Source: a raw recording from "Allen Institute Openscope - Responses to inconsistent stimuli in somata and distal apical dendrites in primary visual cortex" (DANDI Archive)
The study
Mice were habituated over days to repeating visual sequences with consistent features. Inconsistent events were then introduced during two-photon imaging of pyramidal neurons in primary visual cortex, in cell bodies or distal apical dendrites of layer 2/3 or 5, over three or more sessions per mouse.

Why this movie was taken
One of 50 sessions collected to compare responses across compartments and experience; this excerpt was not chosen for what it shows. Awake head-fixed female (Cux2-CreERT2;Camk2a-tTA;Ai93, 96 days) on a running disc. Plane stated as layer 2/3 cell bodies, 175 µm deep. One grey panel: GCaMP6f, brighter when calcium rises with activity. Images A, B, C, D, then grey, last 0.3 s each, repeating every 1.5 s (first A at 1.3 s); mean orientation varies between repeats. An inconsistent image replaces D at 17.2, 18.7, 20.2 and 21.7 s. Separate records: running about 1-3 cm/s at 28-38 s, otherwise near 0; pupil about 0.42 mm early, peaking at 0.62 mm at 34-36 s, 0.54 mm at the end. 160 frames, 0-47.58 s, nine raw frames averaged each (about 0.3 s), so faster changes are blurred. Motion-corrected by the authors, lightly smoothed, fixed contrast; bleaching uncorrected. 0.781 µm per pixel; possibly rotated or mirrored.

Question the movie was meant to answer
Does fluorescence change, where and when, relative to the regular images, the inconsistent images and the animal's running or pupil size?

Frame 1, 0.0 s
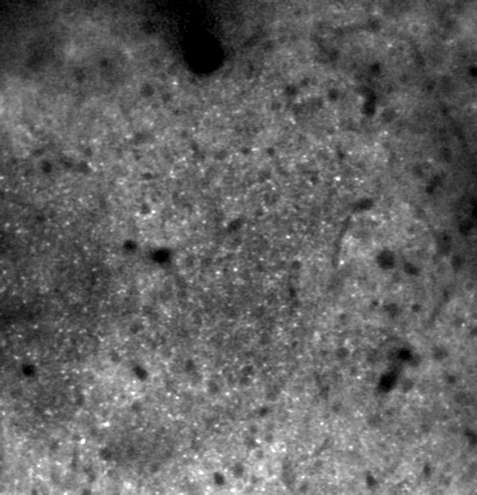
This is the upper primary visual cortex of an awake mouse, where Cux2-lineage pyramidal neurons carry GCaMP6f. Spikes open voltage-gated calcium channels, and the calcium that enters brightens the sensor. In other work, visual input from the thalamus and feedback from higher areas converge on these cells, while locomotion and arousal change their gain. The experiment asks whether an image that breaks a learned A-B-C-D sequence evokes a different response.

Most of the signal here comes from neuropil, the dense mesh of dendrites and axons, with fine bright puncta that are probably dendrites in cross-section, spines or boutons. The plane is stated to hold cell bodies, yet only a few faint rings suggest somata with sensor-free nuclei. The many small dark discs, about 10 µm across, are probably dim or unlabelled cell bodies and small vessels, since blood excludes the sensor. The large dark hollow at one edge is probably a bigger vessel and its shadow, and short dark streaks elsewhere fit capillaries.

The mouse is still and its pupil fairly small, suggesting quiet wakefulness. No soma stands out as strongly active, but one frame cannot separate resting calcium from sensor expression, so the bright puncta are not yet evidence of firing.

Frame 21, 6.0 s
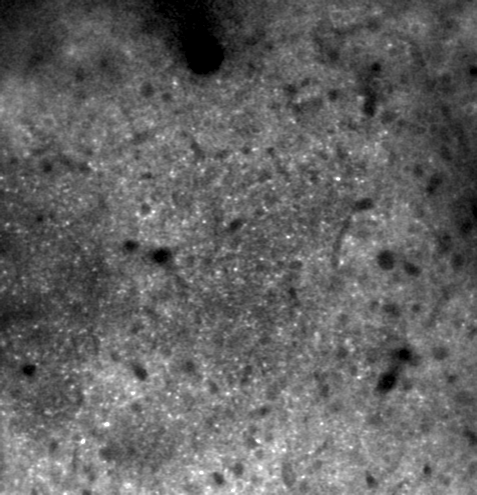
The layer 2/3 network shows no clear calcium response as the regular sequence begins: three full A-B-C-D repeats pass and a fourth starts, yet no soma lights up and the neuropil does not brighten after the first A. Moments falling during A, C and D look alike. The whole field dims by less than 1% at about 5.4 s, a change too small and too general to be a visual response in tuned cells. It comes with a tissue jitter of only about 0.1 µm, so slight movement or a small change in blood absorption is possible.

The brightest puncta keep their positions and nearly their intensity, so their brightness probably reflects local sensor density, resting calcium or autofluorescence more than bursts of firing. Capillary-like streaks and dark discs vary no more than the frame noise, so the tissue is holding its depth well while the mouse sits still.

This does not mean the cells are silent. In other work, layer 2/3 pyramidal neurons fire sparsely, and one or two spikes, or weak synaptic input in single spines, would be diluted by the averaging. With the mouse nearly still, this stretch is a quiet baseline for the inconsistent images.

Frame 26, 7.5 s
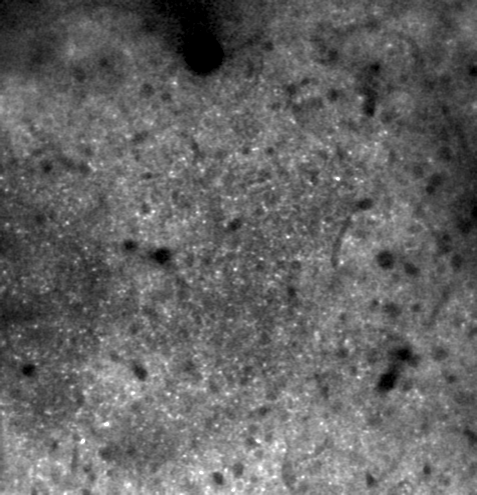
The layer 2/3 network still shows no clear calcium response across one full cycle of B, C, D and grey. The start and end of this interval fall at nearly the same point in successive A images, and the neuropil ends only about 0.7% brighter. That rise recovers from the small dip before it and climbs through images and grey alike, so it does not follow any one image. No soma brightens and then decays in between, as GCaMP6f would after a burst of spikes. The brightest puncta persist through the grey gap as well as the images, which fits the idea that they mark local sensor density or autofluorescence more than visual drive.

The unlabelled structures, including the curved capillary, keep their contrast within frame noise, and the tissue moves sideways by no more than about 0.2 µm. A stable plane makes the absence of somatic transients more convincing here. A slow drift of this size, shared across the field, could come from slight tissue movement or blood volume, and is weak evidence of firing.

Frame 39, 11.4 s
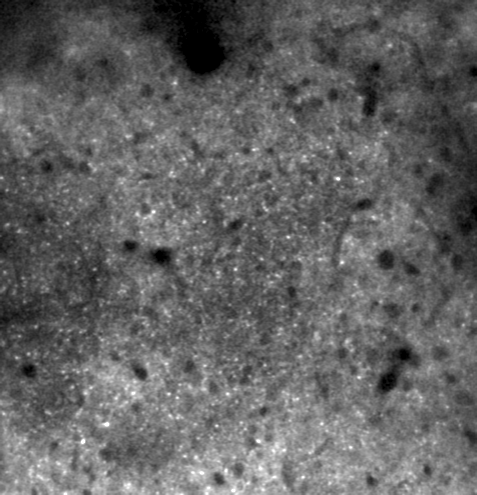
The layer 2/3 population still gives no visible calcium response locked to the images as more than two further regular cycles pass. The whole field does brighten by a fraction of a percent to about 9.6 s, then dims by about 1% to 11.4 s. This slow swell spans more than two repeats and is shared across the field, so it is not a response to A, B, C, D or grey. It could be a small change in arousal, blood volume or tissue position, and nothing here separates them. No soma brightens and then decays. Mean orientation changes between repeats, so each cycle should favour a differently tuned subset of cells. In mouse visual cortex these subsets are intermingled, so sparse firing among them could leave the summed neuropil nearly flat. Adaptation to a familiar sequence could also weaken responses, but these frames cannot test that.

One local change is more persistent. A dim spot about 5 µm across near the brightest central punctum is slowly filling in, while its surroundings stay steady. GCaMP6f transients are much faster, so an unlabelled process shifting out of the plane is probable, although a slow local calcium rise is not excluded. The larger vessels keep their contrast within frame noise, so a general depth change is unlikely.

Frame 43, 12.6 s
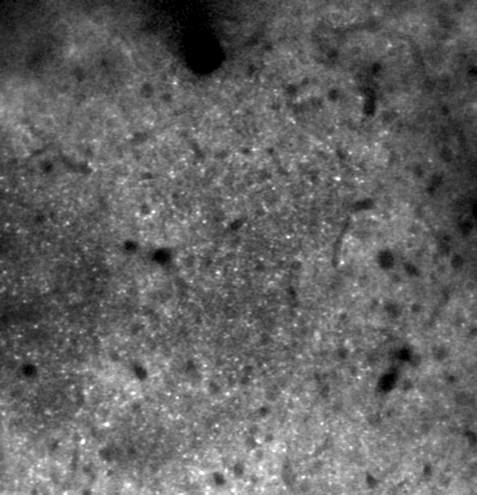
The layer 2/3 network passes from D through grey into A, B and C of the next repeat without a visible calcium response. No soma brightens at the return of A, and the neuropil varies by only about 0.2%. Puncta around the small dark disc near the paired dark profiles persist in grey and during the images, so they still give no sign of stimulus-locked firing. A gap of only 0.3 s would also leave GCaMP6f little time to decay, so a small sustained visual drive could show no dip.

The curved capillary and the short vessel segment joining it keep their contrast apart from single-frame noise, and their width does not change. There is therefore no sign of dilation or of a depth shift while the mouse is still, and the missing response cannot be blamed on the plane moving here.

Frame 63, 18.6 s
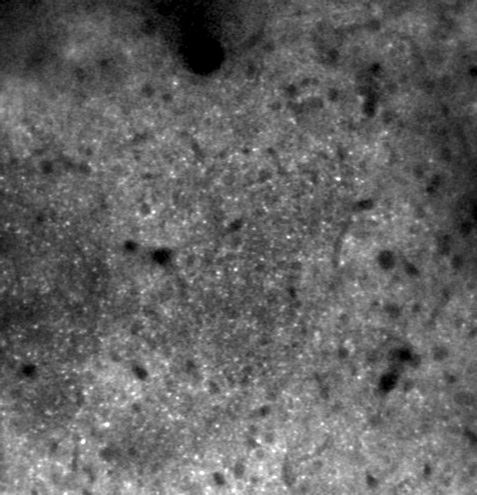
The layer 2/3 network shows no clear calcium response to the first inconsistent image, which replaced D at 17.2 s. About half a second later, no soma stands out and the neuropil matches the same point in the cycle after a regular D three seconds earlier. The bright puncta around the small dark disc near the paired dark profiles also keep their pattern.

This does not rule out a mismatch signal. In other work, responses to unexpected images can be confined to a minority of cells, and a brief GCaMP6f transient could have largely decayed before some of these moments. The second inconsistent image is only just due, so it is not yet tested.

The clearest change is slow and local. A dim patch about 10 µm across, between a dark streak and a small dark disc, fills in from about 81% to 86% of its surroundings, while both neighbours keep their contrast. The smaller dim spot near the brightest central punctum also reaches the level of the mesh around it. Both rises began before the inconsistent image and run smoothly through it, so they are not responses to it. Unlabelled processes leaving the plane would explain them, and a slow calcium rise in a dim cell is possible. A general depth shift would probably have altered the neighbouring structures as well.

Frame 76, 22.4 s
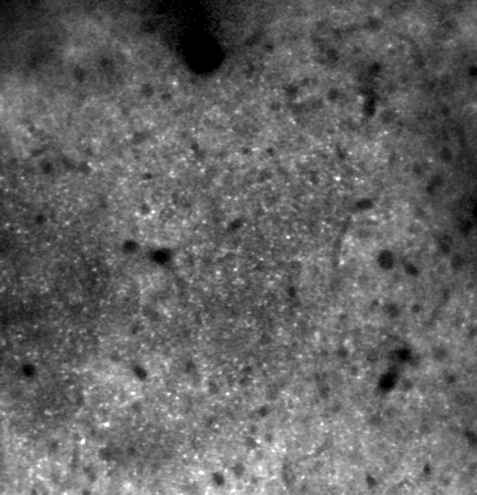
The layer 2/3 population shows no clear calcium response as the remaining three inconsistent images pass. Averaged over all four, the field changes by less than 0.1% in the second after onset, which lies inside the spread seen after regular D images. The strongest cell-sized sites rise by about 2%, no more than after regular Ds. The neuropil does not build up across the run either, so there is no sign of a growing mismatch signal or a general rise in excitability. A small minority of responding cells could still be hidden, especially with so few recognisable somata in this plane and only four events.

The dim patch between the dark streak and the small disc continues to fill slowly, without a step at any inconsistent image. The vessel-like streaks and dark discs hold their contrast and neighbouring puncta hold their places, so the tissue is stable enough for this to be a fair test of large responses, though not of small ones.

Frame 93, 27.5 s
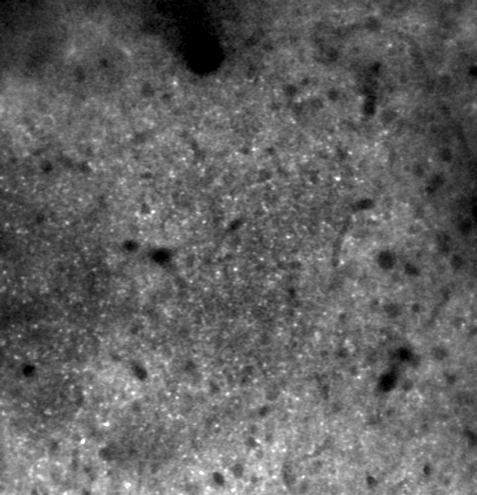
The layer 2/3 network returns to the regular sequence with no clear rebound, suppression or lingering calcium signal from the inconsistent images. The first restored D passes without any soma brightening. Two moments in B, one repeat apart, look alike, as do two in the grey gap, and the neuropil holds its level until about 26.6 s. A large, sustained mismatch response therefore looks unlikely, although a few sparse responders could still be missed.

From about 26.6 to 27.5 s the whole field then dims by about 1%. No image in the sequence is new at this point, but the pupil record is just starting to rise and running is imminent. The dimming is therefore probably linked to the change of state, for example bracing that moves the tissue slightly or more blood absorbing the light. Lower calcium across the whole neuropil is possible but would oppose the gain increase usually reported with arousal.

The dim patch between the dark streak and the small disc has nearly filled in. The curved capillary and other vessel-like lines keep their contrast within noise and no vessel widens visibly.

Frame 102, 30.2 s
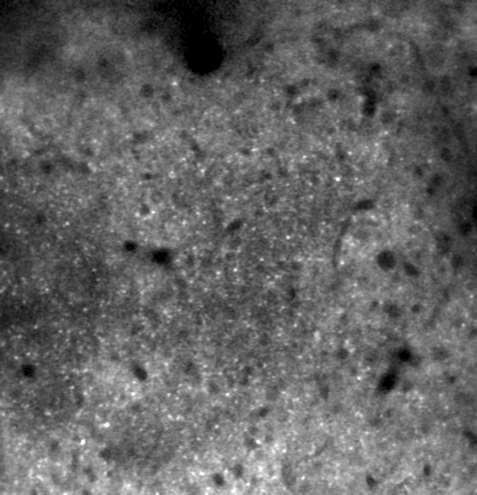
Running starts at about 28 s, but the layer 2/3 network shows no clear calcium response in its first two seconds. No soma brightens, and the neuropil only recovers most of the 1% it lost just before. In other work, running increases layer 2/3 excitatory responses, though the simple idea that VIP interneurons achieve this by silencing somatostatin cells does not hold during visual stimulation [PMC5030095]. A strong, widespread effect of that kind is not visible here. The running is slow and the pupil has yet to peak, so arousal may still be building, or the gain change may be confined to a few cells.

The tissue moves more than at any time so far, shifting sideways by roughly 0.5 µm between about 28.7 and 30.2 s. Its close timing makes running the likely cause. At 30.2 s a patch of central neuropil about 25 µm across abruptly dims by about 6%, without a visible vessel at its centre. Falling calcium rarely looks so sudden after averaging, so something briefly blocking the light, such as blood in overlying tissue, or a local tissue shift is more likely. The cause is not shown. No vessel clearly widens.

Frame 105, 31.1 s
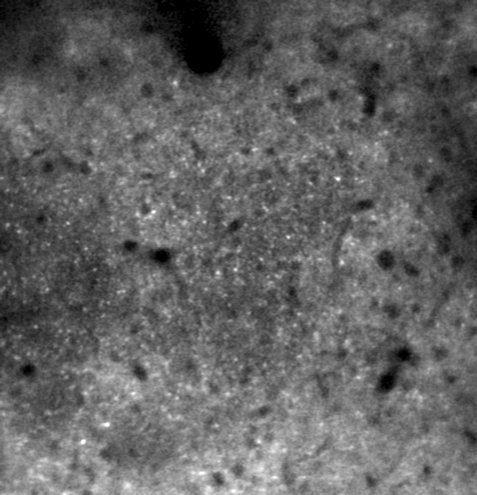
The layer 2/3 network still shows no clear calcium response as B, C, D and then grey pass during running, now about three seconds in. No soma brightens and decays. Instead, neuropil around the large hollow and the adjoining field edge loses about 3%, while the rest of the plane changes by a few tenths of a percent. Any gain increase from locomotion and arousal remains too small, sparse or brief to show.

Many fine puncta soften together by the grey period, their mean contrast falling by about 13%, while the brightest keep their places. Such a simultaneous loss across the field fits movement of the tissue, through the focal plane or blurred by averaging, better than calcium falling in unrelated dendrites and boutons at once. In mouse visual cortex, axial shifts of a few micrometres during running change synapse-sized signals in this way [PMC7318612]. The central dim patch that appeared at 30.2 s persists. The dimming near the hollow could reflect tissue movement or extra blood in superficial vessels absorbing light, though no vessel profile widens.

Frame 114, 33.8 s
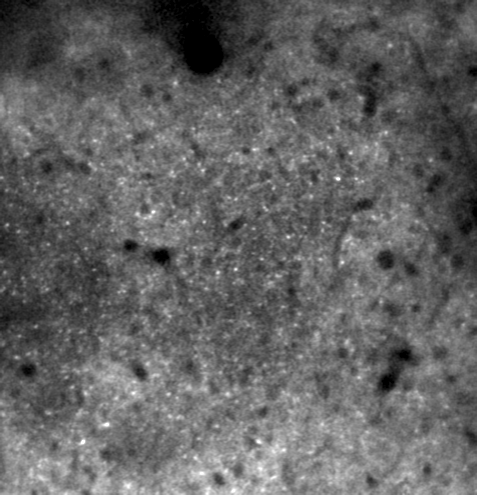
The layer 2/3 network still shows no clear calcium response as almost two more regular cycles pass, although the mouse has now been running for nearly six seconds and its pupil is approaching its peak. Most neuropil looks alike in C and in D one repeat apart, and no soma brightens and decays. Arousal has had longer to build than at running onset, so slow recruitment of a strong, field-wide gain increase now looks less likely. Small gain changes in a few cells remain possible.

The fine puncta that had softened in grey regain most of their contrast at once, although they stay a few percent below their resting level. That quick recovery weakens any reading of the softening as a fall in calcium. The neuropil beside the large hollow is lowest at about 31.4 s, roughly 4% down, and has recovered more than half of this by 33.8 s. The patch of central neuropil that had dimmed abruptly also recovers, over about a second after 32.6 s. Locomotion dilates cortical arteries in other work [PMC7556878], which could darken tissue beneath them, but the vessel profiles in this plane do not widen, so tissue movement remains an equal candidate.

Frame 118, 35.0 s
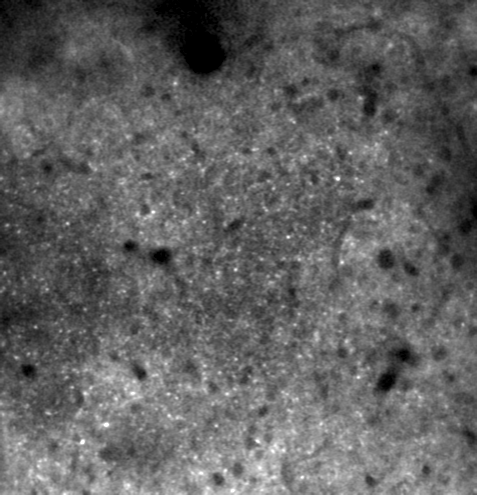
The layer 2/3 network shows no clear calcium response as the pupil reaches its peak during continued running. D gives way to grey, then A, B and C, without any soma brightening and decaying or the neuropil rising field-wide. In other work, dilation during walking goes with sustained cholinergic activity and rapid dilations with noradrenergic activity [PMC5105162], so even near this recording's arousal maximum any gain change stays too small or sparse to show here.

By C, the whole field dims by about 1% and the neuropil around the large hollow by about 3%. Short bright processes and faint ring-like outlines become easier to see in scattered places. They could be dendrites and somata with raised calcium, but the tissue deforms at the same moment: the part of the field farthest from the hollow shifts by up to about 0.5 µm while the nearer part hardly moves. Uneven displacement, which the original in-plane correction cannot remove, is therefore the likelier cause, plausibly driven by running.

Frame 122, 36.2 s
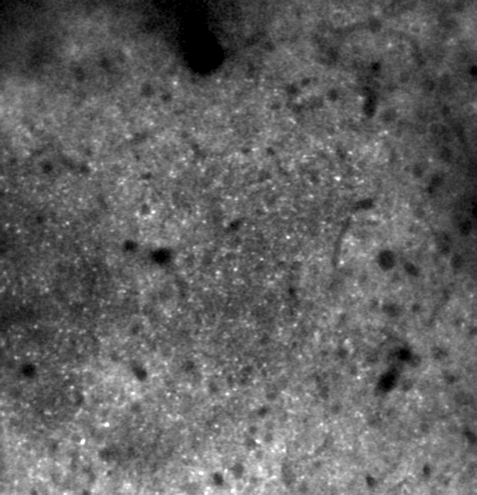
The layer 2/3 network still shows no clear calcium response as C and D give way to grey, then A and B, with the mouse running and its pupil near its peak. The neuropil does not dip in grey and rise when A returns, and no soma brightens, so combined visual drive and high arousal still recruit no field-wide activity visible here.

The tissue makes its largest excursion of the recording, with the part of the field farthest from the large hollow displaced by up to about 0.7 µm at 35.3-35.6 s. Fine puncta lose contrast together, and a thin straight process near an oval dark profile nearly doubles in contrast, then returns to its usual level by 35.9 s. GCaMP6f decay after a dendritic event could be this quick. However, scattered bright processes and rings appear and fade with the displacement, and most of the shift is gone by 36.2 s. This joint reversal strengthens the earlier reading that the tissue moved. The mouse had hardly moved its brain at rest, so running probably drives it.

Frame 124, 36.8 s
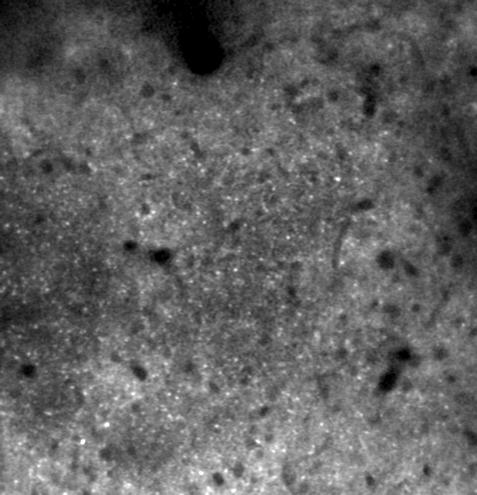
The layer 2/3 network still shows no clear calcium response as B, C and D pass with the mouse running and its pupil just past its peak. No soma fills with signal, and the neuropil falls slightly instead of rising: the field as a whole loses a few tenths of a percent, and the region around the large hollow is again about 3.5% below its resting level.

A few thin bright processes and faint ring-like outlines, probably somata with sensor-poor nuclei, are again slightly easier to see in D, more weakly than at about 35 s. A second dendritic calcium event is possible. However, the tissue has just shifted by roughly 0.3 µm as one piece, and the features appear together with the dimming near the hollow. The same combination at the previous displacement suggests that the tissue is moving between similar positions, plausibly with the running, instead of cells firing. Orientation also varies between repeats, so one reappearance cannot be tied to an image.

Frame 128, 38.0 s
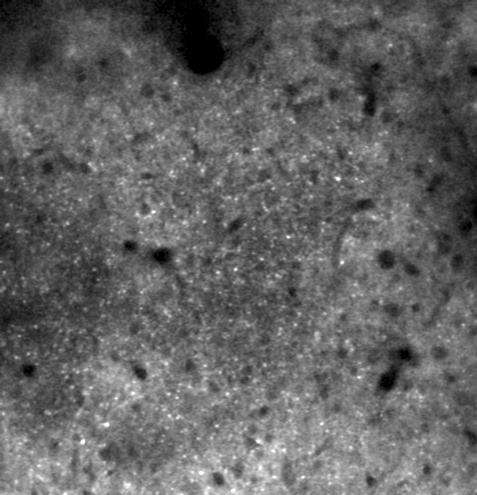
The layer 2/3 network still shows no clear calcium response as D gives way to grey, then A, B and C, with running ending at about 38 s and the pupil past its peak. No soma brightens and decays. About ten seconds of slow running has therefore passed without visible field-wide recruitment.

The whole field recovers by nearly 1%, and the neuropil around the large hollow regains most of what it had lost, rising from about 3.5% to 1% below its resting level. Fine puncta across the field regain their contrast together, reaching their resting level by about 37.7 s, and the tissue returns close to its earlier position. A pair of puncta brightening at A can be explained by this general return. Local calcium entry into a dendrite or bouton is possible, but one unrepeated brightening shared with so many other puncta cannot be tied to the image. The climb continues through grey and images alike, so it follows the end of running better than the visual sequence.

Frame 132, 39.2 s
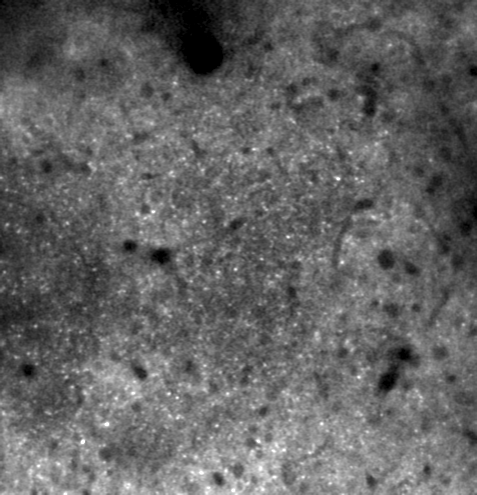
The layer 2/3 network shows no clear calcium response as the mouse stops running and C, D, grey, A and B pass. No soma brightens and decays. Most neuropil holds its level, while the region around the large hollow keeps recovering and ends about 1% above its resting level. The pupil record is falling but still averages about 0.50 mm, so only the movement has ended and arousal may still be elevated.

The slow brightening beside the hollow runs through grey and images alike and is confined to one part of the field, so it is not visual drive. Blood leaving overlying vessels after the running bout, or the tissue settling, would both explain it. The thin straight process near the oval dark profile stays at its usual faint level throughout, and the curved capillary keeps its contrast. There is therefore no local dendritic event to explain at this point.

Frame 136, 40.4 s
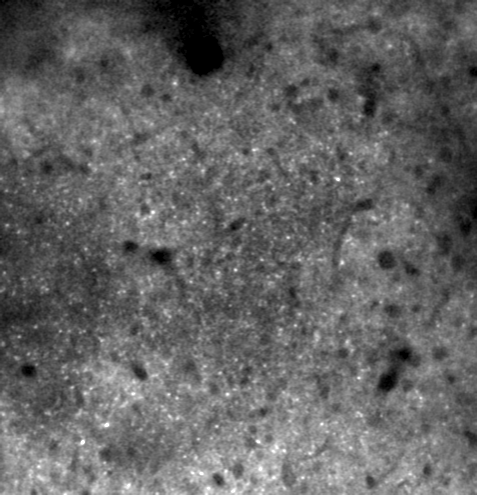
The layer 2/3 network shows no clear calcium response in the second or two after running stops, as B, C, D and grey pass and A returns. No soma brightens and decays. The brighter neuropil opposite the large hollow keeps its level through the images and grey, so there is no sign of fading visual drive there. The neuropil around the hollow instead rises further, to about 3% above rest, overshooting the level it held before running. This slow, one-sided rise fits altered blood volume above the plane or a change of tissue position better than calcium.

At about 39.6-39.8 s the whole plane also shifts sideways by roughly 0.3-0.4 µm and does not return by 40.4 s. Bright arcs around faint discs can change with such a shift, so they are weak evidence of perisomatic calcium. The mouse has stopped running, so this movement is probably a postural adjustment as the animal settles. It shows that displacement does not depend on running alone, although it was almost absent in the long rest before the bout.

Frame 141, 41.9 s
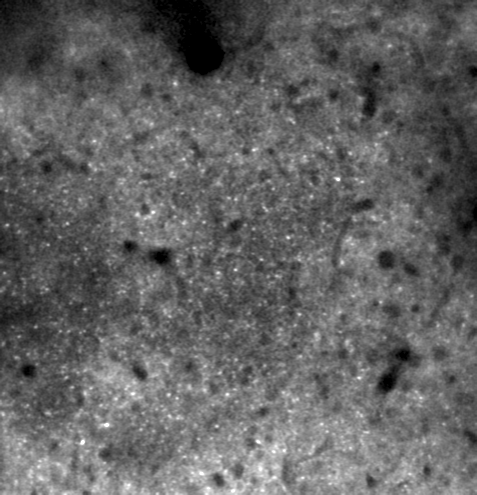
The layer 2/3 network shows no clear calcium response as A, B, C, D and grey pass and A returns, almost four seconds after running stopped. The brighter neuropil opposite the large hollow does not brighten with these images and stays within a few tenths of a percent. No soma brightens and decays, and there is no network-wide rebound or suppression as the animal settles.

The neuropil around the hollow falls from about 3% above rest back to its resting level. Its fall after a rise that outlasted the running by two seconds resembles a slow circulatory or mechanical recovery more than a neural response to the images. The plane keeps the sideways offset of about 0.25 µm acquired at 39.7 s.

By 41.9 s a small patch of central neuropil, roughly 10 µm across, has dimmed abruptly by nearly 10%. It resembles the larger patch that dimmed at 30.2 s. A sudden loss on this scale is not what a sensor reporting spikes would show, so a brief local blockage of light or a moving unlabelled structure is probable, but its identity is not shown. The larger vessels keep their contrast.

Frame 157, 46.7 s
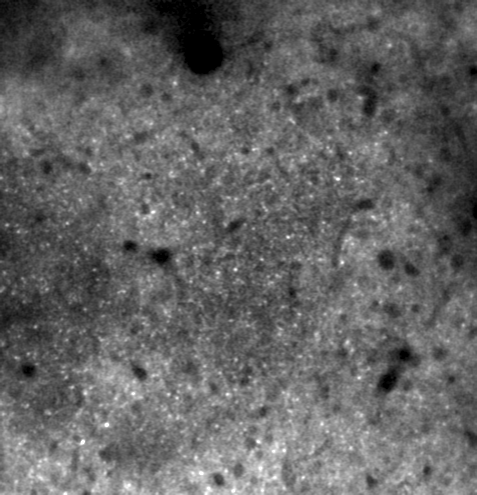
The layer 2/3 network still shows no clear calcium response to the regular sequence. Three moments in D, one repeat apart, look alike, as do two in A and two in B. Orientation varies between repeats, so no differently tuned subset large enough to show here is being recruited. No soma brightens and decays. The pupil record falls to about 0.44 mm at 42-44 s, then rises again to an average of 0.54 mm over the last two seconds, so arousal returns instead of settling. The neuropil brightens by only about 0.7% over this stretch, too gradual to be image-locked.

The small central patch that dimmed at 41.9 s recovers over about 1.5-2 s. The curved capillary and other vessel-like lines keep their contrast within noise, but the puncta remain a few percent less distinct than before running, so the plane has not fully returned to its original position.

Overall, inconsistent images, running and pupil dilation produced no field-wide calcium response visible here. In two earlier sessions of this mouse, many somata flashed on and off at the same stated depth, so this recording appears to report calcium poorly. Sparse responses could still be hidden, and uncorrected bleaching could mask a slow rise.

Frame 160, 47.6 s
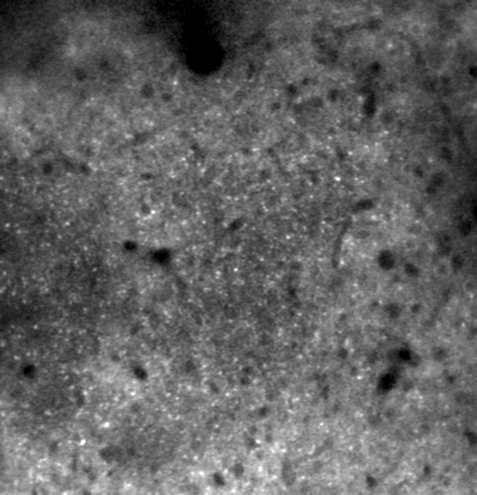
The layer 2/3 network reaches the end of the recording with no clear calcium response as B passes through C and D into grey. No soma brightens and decays, and the brightest puncta beside the oval dark profile keep their places and most of their intensity. The pupil has widened again and the disc record shows a slight backward movement, so the animal is probably becoming more aroused, without a visible field-wide rise in calcium.

The whole field dims by about half a percent in the final moments. The dimming is strongest around the large hollow, at about 1%, while in the brighter neuropil opposite it is no larger than frame noise. The hollow's surroundings also dimmed with running and pupil dilation, so this probably reflects blood volume or tissue movement more than lost visual drive. The recording stops before A returns, so recovery cannot be tested.

The curved capillary keeps its contrast within noise. A bright arc beside the small discs near the field's upper vessels could change with perisomatic calcium, but a single weaker frame cannot show that.

